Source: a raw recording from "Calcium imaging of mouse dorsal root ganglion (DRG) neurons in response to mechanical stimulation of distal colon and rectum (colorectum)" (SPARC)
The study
The authors image whole DRGs (T12 to S1) still connected to the colorectum ex vivo, and record neuronal calcium during mechanical stimulation (distension, mucosal shear) and then chemical stimulation, to characterise colorectal afferents and map where they lie.

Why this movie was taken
It is one of many routine recordings, not chosen for what it shows, and may be uneventful. It films an L1 ganglion of a female mouse (14.8 weeks, saline group); the file name indicates mucosal shear, fluid flow along the colorectal lining. VGLUT2 neurons express GCaMP6f (brighter when calcium rises); only a small share of a ganglion's neurons serve the colon. Widefield. Top: fluorescence as deposited, reduced in size. Bottom: same field, aligned, showing each spot's rise over baseline relative to its surroundings (black none, white 4%), lightly smoothed; it hides field-wide changes, and focus shifts, movement or debris can light it up; rings or crescents are probably dust. 175 frames, 0 to 34.8 s by the caption, one kept in 12, so brief events can be missed. The record's pixel size and frame rate do not fit this file. Stimulus onset and scale are not recorded.

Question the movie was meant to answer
Do any neurons in this ganglion change their calcium signal during colorectal mucosal shear, and if so, which and when?

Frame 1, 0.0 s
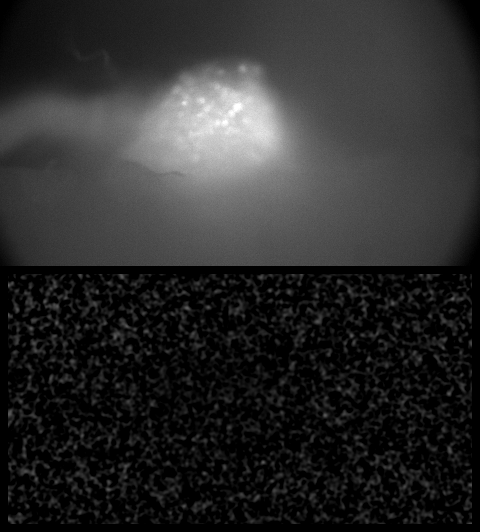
This L1 dorsal root ganglion holds the cell bodies of sensory neurons, each with one axon that splits into a branch toward peripheral tissue and a branch toward the spinal cord. Because the ganglion is still connected to the colorectum, fluid shearing the mucosa can deform the endings of colonic afferents and open mechanosensitive channels. Spikes then travel up the nerve, and those that invade the soma open voltage-gated calcium channels, so GCaMP6f brightens within a fraction of a second and fades more slowly as calcium is cleared. The VGLUT2 driver labels glutamatergic neurons, which include most sensory neurons, whatever organ they serve, so only a few of these cells could be expected to answer.

For now the ganglion looks quiet. Several dozen somata stand out in its upper and central part, above a haze from out-of-focus cells, and a dimmer bundle, either nerve or root, joins it on one side. The brightest somata are not necessarily firing: they may express more sensor, lie nearer the focal plane, or hold high resting calcium, as injured cells can. The map of rise over baseline shows only fine noise, slightly fainter over the ganglion, probably because brighter tissue gives a steadier fractional signal. It holds no soma-shaped signal, so no neuron is detectably active yet.

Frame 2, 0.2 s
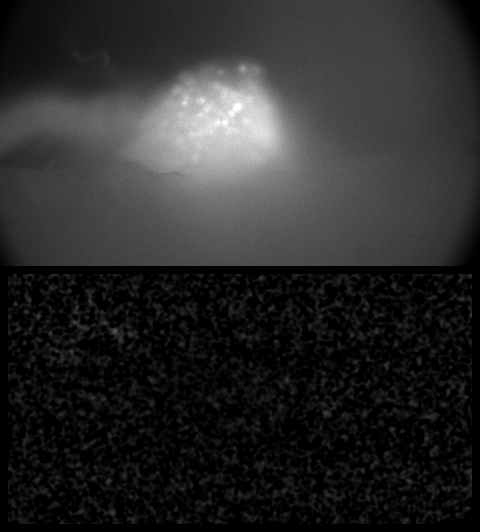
The ganglion's neurons remain quiet over this fifth of a second. GCaMP6f can report a burst of spikes within such an interval, yet no soma brightens against its neighbours, and the brightest cells keep the same pattern, which fits stable differences in sensor level, focus or resting calcium rather than new firing.

The only faint rise lies outside the cluster of cell bodies, beside a loose strand and near the upper margin of the nerve or root. It is patchy, barely above the noise and not soma-shaped. Slight movement of the strand, and perhaps of filmy tissue beside it, explains it better than calcium entering axons, which should follow the bundle's course. Bath flow could cause that. This does not show that the colonic afferents are unresponsive: shear may not have begun, or any spikes may be too few to raise somatic calcium detectably.

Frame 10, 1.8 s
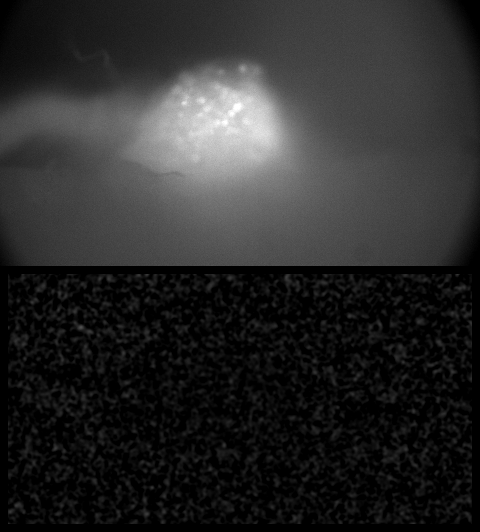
The ganglion's neurons stay quiet through 1.8 s: no soma rises above its neighbours, and the map over the cell bodies holds only noise that changes from frame to frame. In earlier whole-ganglion recordings of colorectal afferents, a single spike usually raised somatic GCaMP6f by more than 3%, and the signal recovered within one to two seconds (PMC6513768). The resolved somata here fluctuate by only about 0.4% between frames, so even a spike of that size should show across several frames. Deep, dim or hazy cells could still hide one.

The faint patch beside the nerve or root faded within about half a second without spreading along the bundle, and a weak speck now lies on the loose strand instead. That supports slight movement of the strand over axonal calcium entry. With stimulus onset unknown, this stretch serves best as a resting reference: there is no detectable spontaneous firing against which a later shear response would have to be separated.

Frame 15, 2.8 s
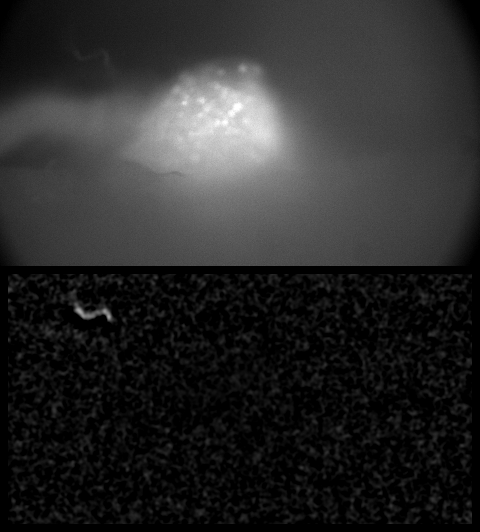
The neurons still show no detectable calcium response, and the one clear change is probably mechanical: the loose strand beside the nerve or root is on the point of moving. Between 2.6 and 2.8 s a rise traces most of the strand's bent shape at once, on the side away from the nerve, with a darker margin on the nerve side. In the fluorescence the strand still lies at its resting place at 2.8 s, so the map, which is smoothed in time, is probably already blending in a jerk that starts at the very end of this interval. Calcium entering an axon would brighten it in place, so a sideways shift fits better, and it strengthens the earlier reading of the weak specks here as movement. The strand is probably loose connective tissue or a stray nerve fibre.

The jolt could come from bath flow, a tug passed along the attached tissue, or fluid starting in the colorectum, but it cannot be taken as shear onset. No soma brightens with it, so if the afferents were stimulated, none has yet produced a detectable somatic calcium rise.

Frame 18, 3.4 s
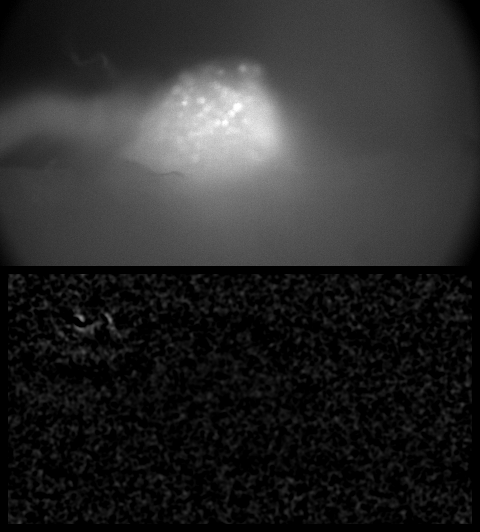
The neurons remain quiet while the strand beside them whips out and back past its resting place. At 3.0 s it has swung away from the nerve or root and toward the ganglion by more than its own width; at 3.2 s it is nearly back, and by 3.4 s it has crossed to the nerve side by roughly its own width. The map, smoothed in time, shows this as a strong rise that breaks up and reappears on the other flank. Calcium in a fibre would brighten and fade in place, so this is movement.

At the 3.0 s peak a faint band of rise also lies near the upper margin of the nerve or root, but the nerve's own edge does not shift measurably, by less than about a fiftieth of the strand's excursion. The bundle is therefore not being tugged with the strand, and local bath flow around a loosely tethered fibre becomes the better guess; neither can be tied to mucosal shear. No soma-shaped rise appears within 0.4 s of that peak, so the disturbance evoked no detectable firing in the visible neurons.

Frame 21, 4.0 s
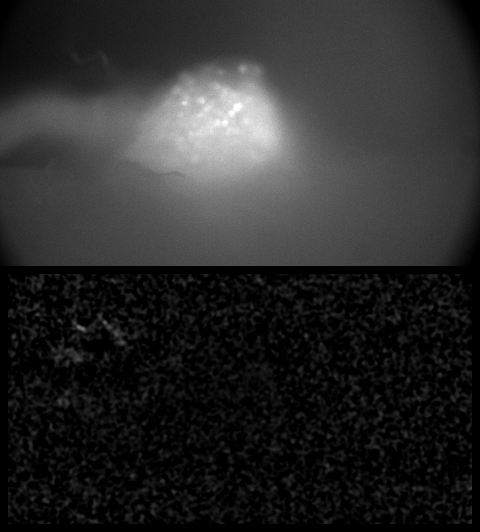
The neurons still show no detectable calcium response, while the neighbouring strand keeps swinging. At 3.6 s it has gone back out, away from the nerve and toward the ganglion, in nearly the same direction as its first swing and almost as far. It is close to rest at 3.8 s and over on the nerve side again at 4.0 s, by about half its width. So it has crossed its resting place back and forth within a second, as a fibre tethered at one end would in moving fluid. The true rhythm may be faster than these sparse frames can show.

At 4.0 s a faint patch returns near the upper margin of the nerve or root. It is diffuse and does not follow the bundle, and it comes with the strand's shift toward the nerve, so movement remains likelier than axonal calcium. Any afferents stimulated during the first jolt have had about a second to show a strong somatic response, and none has appeared, though weak firing could be missed.

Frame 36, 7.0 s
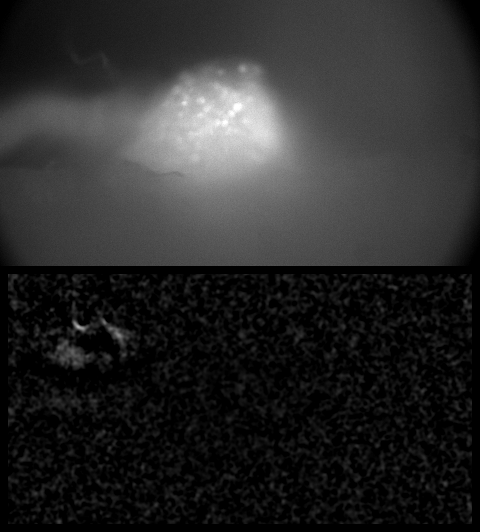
The neurons still show no detectable calcium response, while the strand beside them is pushed over more slowly. From about 4.4 to 6.2 s it sits slightly off its resting place, toward the nerve or root and away from the ganglion, and the rises on it and near the nerve's upper margin stay weak. From 6.4 s the shift grows in the same direction, and at 7.0 s it reaches about half the strand's width or a little more, with the patch strengthening in step. This steady lean differs from the earlier whipping and suggests a sustained push or pull on the strand.

The patch lies across the dim gap and the nerve's upper margin and brightens by only about 0.4%, while the nerve's edge itself stays put. It is probably filmy tissue or out-of-focus blur moving with the strand, not the bundle being displaced, and it does not run along the bundle as axonal calcium should. The faint rise deeper in the map lies near the nerve's far margin and has no clear counterpart in the fluorescence. A change in bath flow could produce all this. If it marks shear starting, which cannot be established, no visible afferent soma has responded yet.

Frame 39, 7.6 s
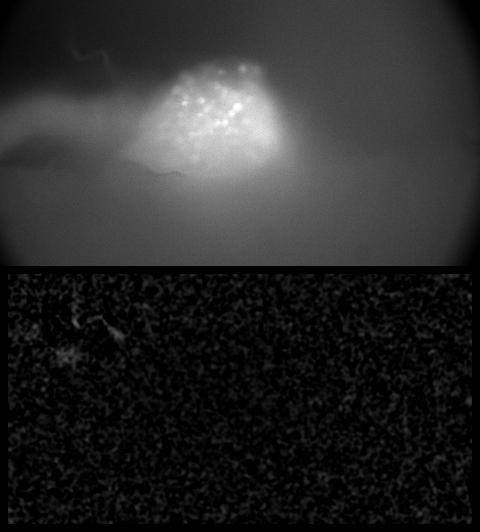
The neurons remain without a detectable calcium response, and the strand beside them starts to swing back. It and the patch near the upper margin of the nerve or root hold nearly steady from 7.0 to 7.2 s, and by 7.4 s the strand has given up about half of its shift toward the nerve. By 7.6 s that part is almost gone, yet the strand still leans away from the ganglion, so it has swung round and has not simply retraced its path. The patch shrinks as the strand leaves the nerve side.

This fading is slow enough to resemble GCaMP6f decay, so its speed alone cannot exclude axonal calcium. The patch follows the strand's position, however, and the bundle itself neither brightens along its length nor moves, which fits displaced loose tissue better. The push toward the nerve was therefore temporary, and no soma brightened during or just after it.

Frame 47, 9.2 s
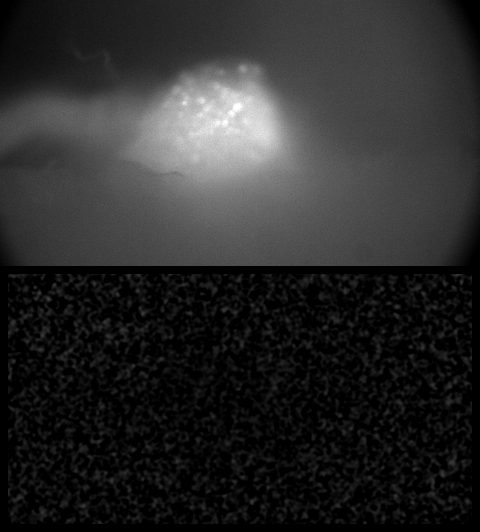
The neurons remain without a detectable calcium response, and the strand beside them settles back to about its baseline position. The return is not smooth. At 7.8 to 8.0 s the strand leans further away from the ganglion than before, which sharpens its rise in the map; it then comes most of the way back by 8.4 s, still wavers at 8.6 to 8.8 s, and is near rest by 9.2 s, when the map is nearly featureless. The strand itself is still visible in the fluorescence, so it has stopped differing from baseline rather than left the field.

A loosely tethered fibre moved by unsteady fluid and then released would explain this recovery; the nerve or root's edge stays in place throughout. No soma brightened in the roughly two seconds after the shift toward the nerve was strongest at 7.0 s. The disturbance therefore evoked no sizeable somatic signal in the visible neurons, whether or not it had anything to do with mucosal shear.

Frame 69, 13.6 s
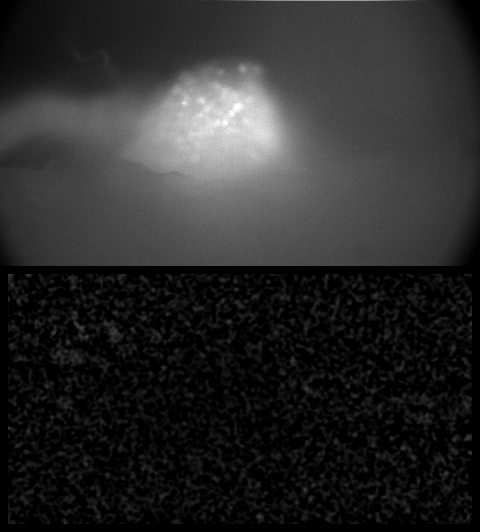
The neurons still show no detectable calcium response, while the strand beside them is briefly displaced three more times. At 9.8 to 10.0 s the strand and the patch near the nerve or root margin show a rise together, both back in the noise by 10.4 s. The pair returns just as strongly at 10.8 to 11.2 s, fades again, and reappears more weakly from about 12.8 s, still present at 13.6 s. Each time the strand shifts slightly toward the nerve, by a fraction of its width. The return of the same pair with the same direction supports one recurring mechanical cause over firing in axons.

Repeated displacement with recovery suggests pulses in the surrounding flow or intermittent tugging, but the spacing, about one second and then two, is too uneven to tell. The ganglion itself makes no matching jump, only a very slow, steady creep, so the whole preparation is not being pulled. No episode is accompanied by a soma-shaped rise, so these disturbances are not detectably exciting the visible neurons.

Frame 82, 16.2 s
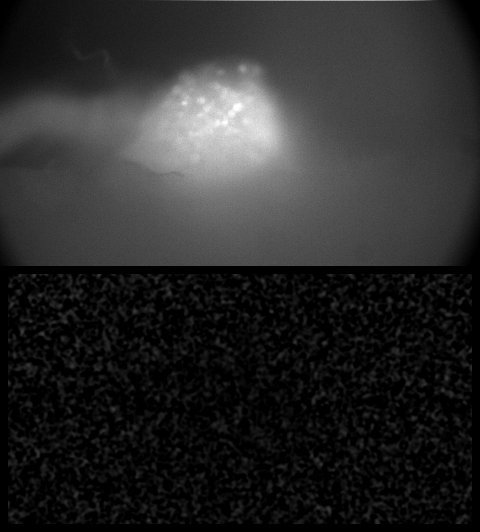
The ganglion's neurons show no detectable calcium response, and the strand beside them returns to baseline after its latest displacement. The rises on the strand and near the nerve or root margin are almost lost in the noise by 14.0 s. They do not clearly return by 16.2 s, and in the fluorescence the strand now holds its position closely. This again fits a loosely held fibre relaxing once the force on it drops.

With the neighbourhood still, the silence of the neurons is fairly informative. The somata that can be resolved vary by only about 0.4% from frame to frame, so a burst raising calcium in an in-focus afferent should stand out clearly. Still, haze from out-of-focus cells dilutes each neuron's fractional change, so a few spikes in a deep or dim afferent could be missed.

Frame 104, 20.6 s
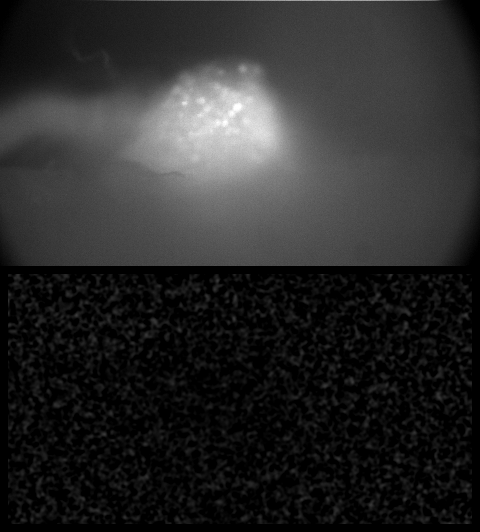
The ganglion's neurons stay quiet from 16.2 to 20.6 s. No soma rises above its neighbours, and no lasting rise appears along the bundle. The strand beside them stays still until about 18.4 s, which gives the cleanest test for firing so far. After that it becomes slightly restless again, wandering by a small fraction of its width, mostly away from the nerve or root, too little to show clearly in the map.

The quiet of about four seconds before this weakens the idea of regular pulsatile bath flow, though unsteady flow or occasional pulls remain possible. If shear is under way, slowly adapting afferents that kept firing should hold somatic calcium raised across several frames. None does so visibly. Mucosal afferents, however, typically answer light mucosal stroking with only a brief burst (PMC6288476), and a weak burst at onset could have escaped detection, or shear may not have started.

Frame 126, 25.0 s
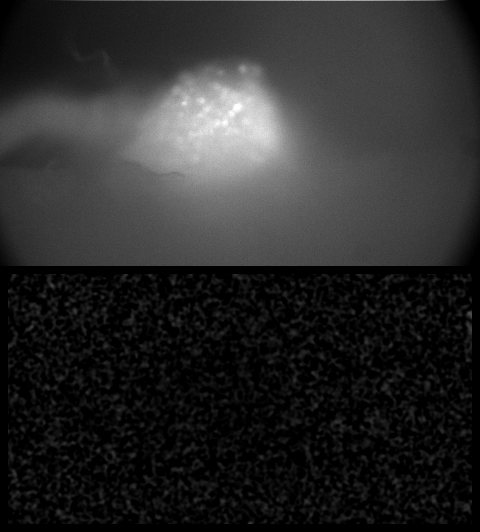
The ganglion's neurons stay quiet from 20.6 to 25.0 s: the somata keep their brightness pattern, and the fluctuations over them neither persist nor take the shape of a cell. The strand beside them does move. At 20.8 s it jumps away from the nerve or root and toward the ganglion by about half its width, with a faint patch in the gap below it that is gone by about 21.4 s, and it shifts the same way more weakly near 21.4 and 23.3 s. This is the direction of the first swings, opposite to the slow lean at 7 s.

Sustained firing strong enough to raise calcium in an in-focus soma should have shown by now, so there is probably none among the clearly visible cells. That silence would not be surprising even during shear. L1 colonic afferents run in the splanchnic nerve, where in mice only about 4% of mechanosensitive colonic afferents are of the mucosal class and muscular-mucosal afferents have not been found (PMC6288476). Sparse firing, responsive cells out of focus, or a stimulus not yet begun would look the same.

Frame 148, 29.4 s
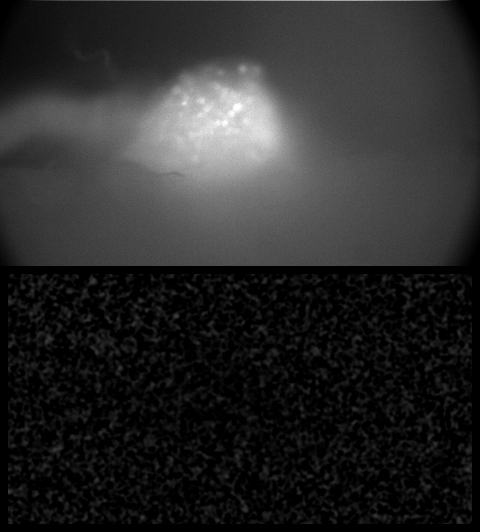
The ganglion's neurons stay quiet from 25.0 to 29.4 s: no soma rises above its neighbours, and the cells keep their brightness pattern. The strand beside them flicks back and forth between about 25.2 and 26.0 s, first away from the nerve or root, then toward it at 25.6 s, then away again, each time by up to about half its width. From then on it rests slightly off its earlier position, away from the nerve and toward the ganglion.

A faint, diffuse rise is hinted at in the gap below the strand in several frames, slightly clearer at 29.4 s but close to the noise. The map barely shows the strand's new lean, perhaps because its baseline follows slow change. Axonal calcium should run along the bundle, so the displaced strand is the better explanation. Even with tissue moving again, no visible afferent soma responds, which adds to the case that these movements do not detectably excite the cells in focus.

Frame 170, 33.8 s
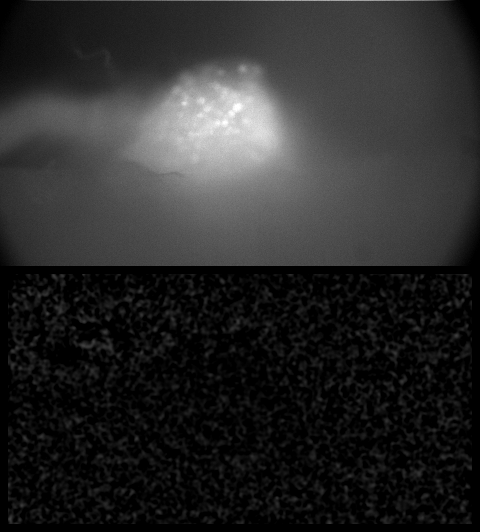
The neurons still show no detectable calcium response, while the strand beside them leans further and sways unsteadily. Its lean away from the nerve or root and toward the ganglion deepens near 30.2 s, eases by 30.6 to 31.2 s, deepens again around 31.8 to 32.4 s, eases at 33.0 s and is back by 33.6 to 33.8 s. The faint patch in the map waxes and wanes with it. The patch now lies in the gap just under the strand's arch, and a dark zone sits near the nerve's upper margin where the earlier patch was.

This is therefore not a repeat of the lean at 7 s but roughly its reverse, with the strand moved the opposite way and bright and dark zones nearly exchanged. Axonal firing would not readily explain that exchange. Waxing and waning over seconds, while the ganglion and nerve edge make no matching movement, makes uneven bath flow plausible. With about a second left, no visible neuron has answered detectably, but without a known shear onset this cannot show that L1 colonic afferents are insensitive to shear.

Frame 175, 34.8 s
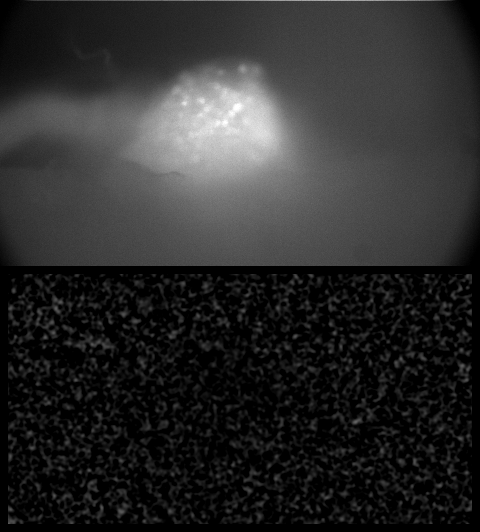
The ganglion's neurons end the recording as they began, with no detectable calcium response. The strand beside them stays leaning away from the nerve or root and toward the ganglion through 34.8 s, and the faint patch below it, with its dark zone near the nerve's upper margin, is clearest around 34.0 to 34.2 s and weaker by 34.6 s. The strand has therefore not returned to its earlier rest position, unlike after the displacements in the first half. In the last frame the grain strengthens across the whole map, including empty bath, so it is noise, perhaps from less smoothing at the end of the recording, and not a burst of firing.

Over the sampled 35 seconds, no visible soma gave a lasting rise, either while the strand moved or in the still stretch between. Averaged over 0.6 s, no resolved soma rose more than about 1% above its surroundings, which is within its noise. Few or none of the in-focus neurons probably serve the sheared mucosa, but sparse spikes, out-of-focus afferents or shear never applied within this window remain possible.

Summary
Shear of the colorectal mucosa can deform colonic afferent endings and open mechanosensitive channels. Spikes that invade the ganglion soma admit calcium through voltage-gated channels, and GCaMP6f brightens. The somata of this L1 ganglion showed no such rise from 0 to 34.8 s: averaged over 0.6 s, none of about 70 resolved cells rose more than about 1% above its surroundings, which is within the noise.

What changed was mechanical and largely confined to a loose strand beside the nerve or root. It whipped back and forth across its resting place from 3.0 to 4.0 s, by more than its own width at 3.0 s, then leaned slowly toward the nerve until 7.0 s and settled by 9.2 s. Smaller shifts came near 10.0, 11.0 and 13.0 s. It was still from about 14 to 18.4 s, grew restless, jumped the other way at 20.8 s, flicked back and forth at 25.2 to 26.0 s, and leaned away from the nerve, unsteadily, to the end. Faint patches near the nerve's upper margin changed with the strand, but the nerve's own edge stayed in place. Paired bright and dark flanks that swap sides fit movement, not axonal calcium. Unsteady bath flow is the simplest guess.

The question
No neuron detectably changed its calcium signal, so there is no responding cell or response time to report. The movie answers the question only partly. It argues against strong or sustained firing in the clearly visible somata, best shown by the mechanically still stretch from about 14 to 18.4 s (for example 16.2 s), and by the absence of a soma-shaped rise during the displacements at 3.0, 7.0 and 20.8 s. In similar recordings a single spike usually raised the signal by more than 3% and recovered within one to two seconds (PMC6513768); a rise of 3% with a half-second decay or slower would mostly have stood out here. A silent L1 ganglion is also plausible biologically: in mouse splanchnic nerves, mucosal afferents make up only about 4% of mechanosensitive colonic units (PMC6288476). The movie still cannot show that L1 afferents are insensitive to shear, because shear onset is unknown and may fall outside the recording. Smaller signals, a deep or dim cell hidden by haze, or a brief event between sampled frames could have been missed.

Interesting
1. The strand moves at uneven intervals (3.0 to 4.0 s, 7.0 s, 10.0 s, 11.0 s, 20.8 s, 25.2 s) while the ganglion and nerve edge make no matching jump. In a distension recording of this same ganglion, the ganglion itself shifts in steps, so a strong pull from the colon can reach it; none is seen here. In two other shear recordings of this ganglion the strand moves at other times, so its motion is unlikely to be locked to shear. That the strand moves is certain; bath flow as the cause is a guess. Stopping perfusion, or filming flow tracers and the colon at the same time, would test it.

2. Movement of tissue beside the ganglion evokes no visible somatic response. The strand may carry no axons of these cells, or the force may be too weak to excite them. Confidence is good for strong firing and lower for single spikes. Graded pulls with nerve recording, followed by nerve stimulation to confirm that spikes reach and light the somata, would test this.

3. A few somata stay much brighter than their neighbours. They may express more sensor, lie nearer focus, or hold high resting calcium after injury. The pattern is certain, its cause unknown. Optical sectioning, a calcium-independent reference dye, and injury or viability markers could separate these.

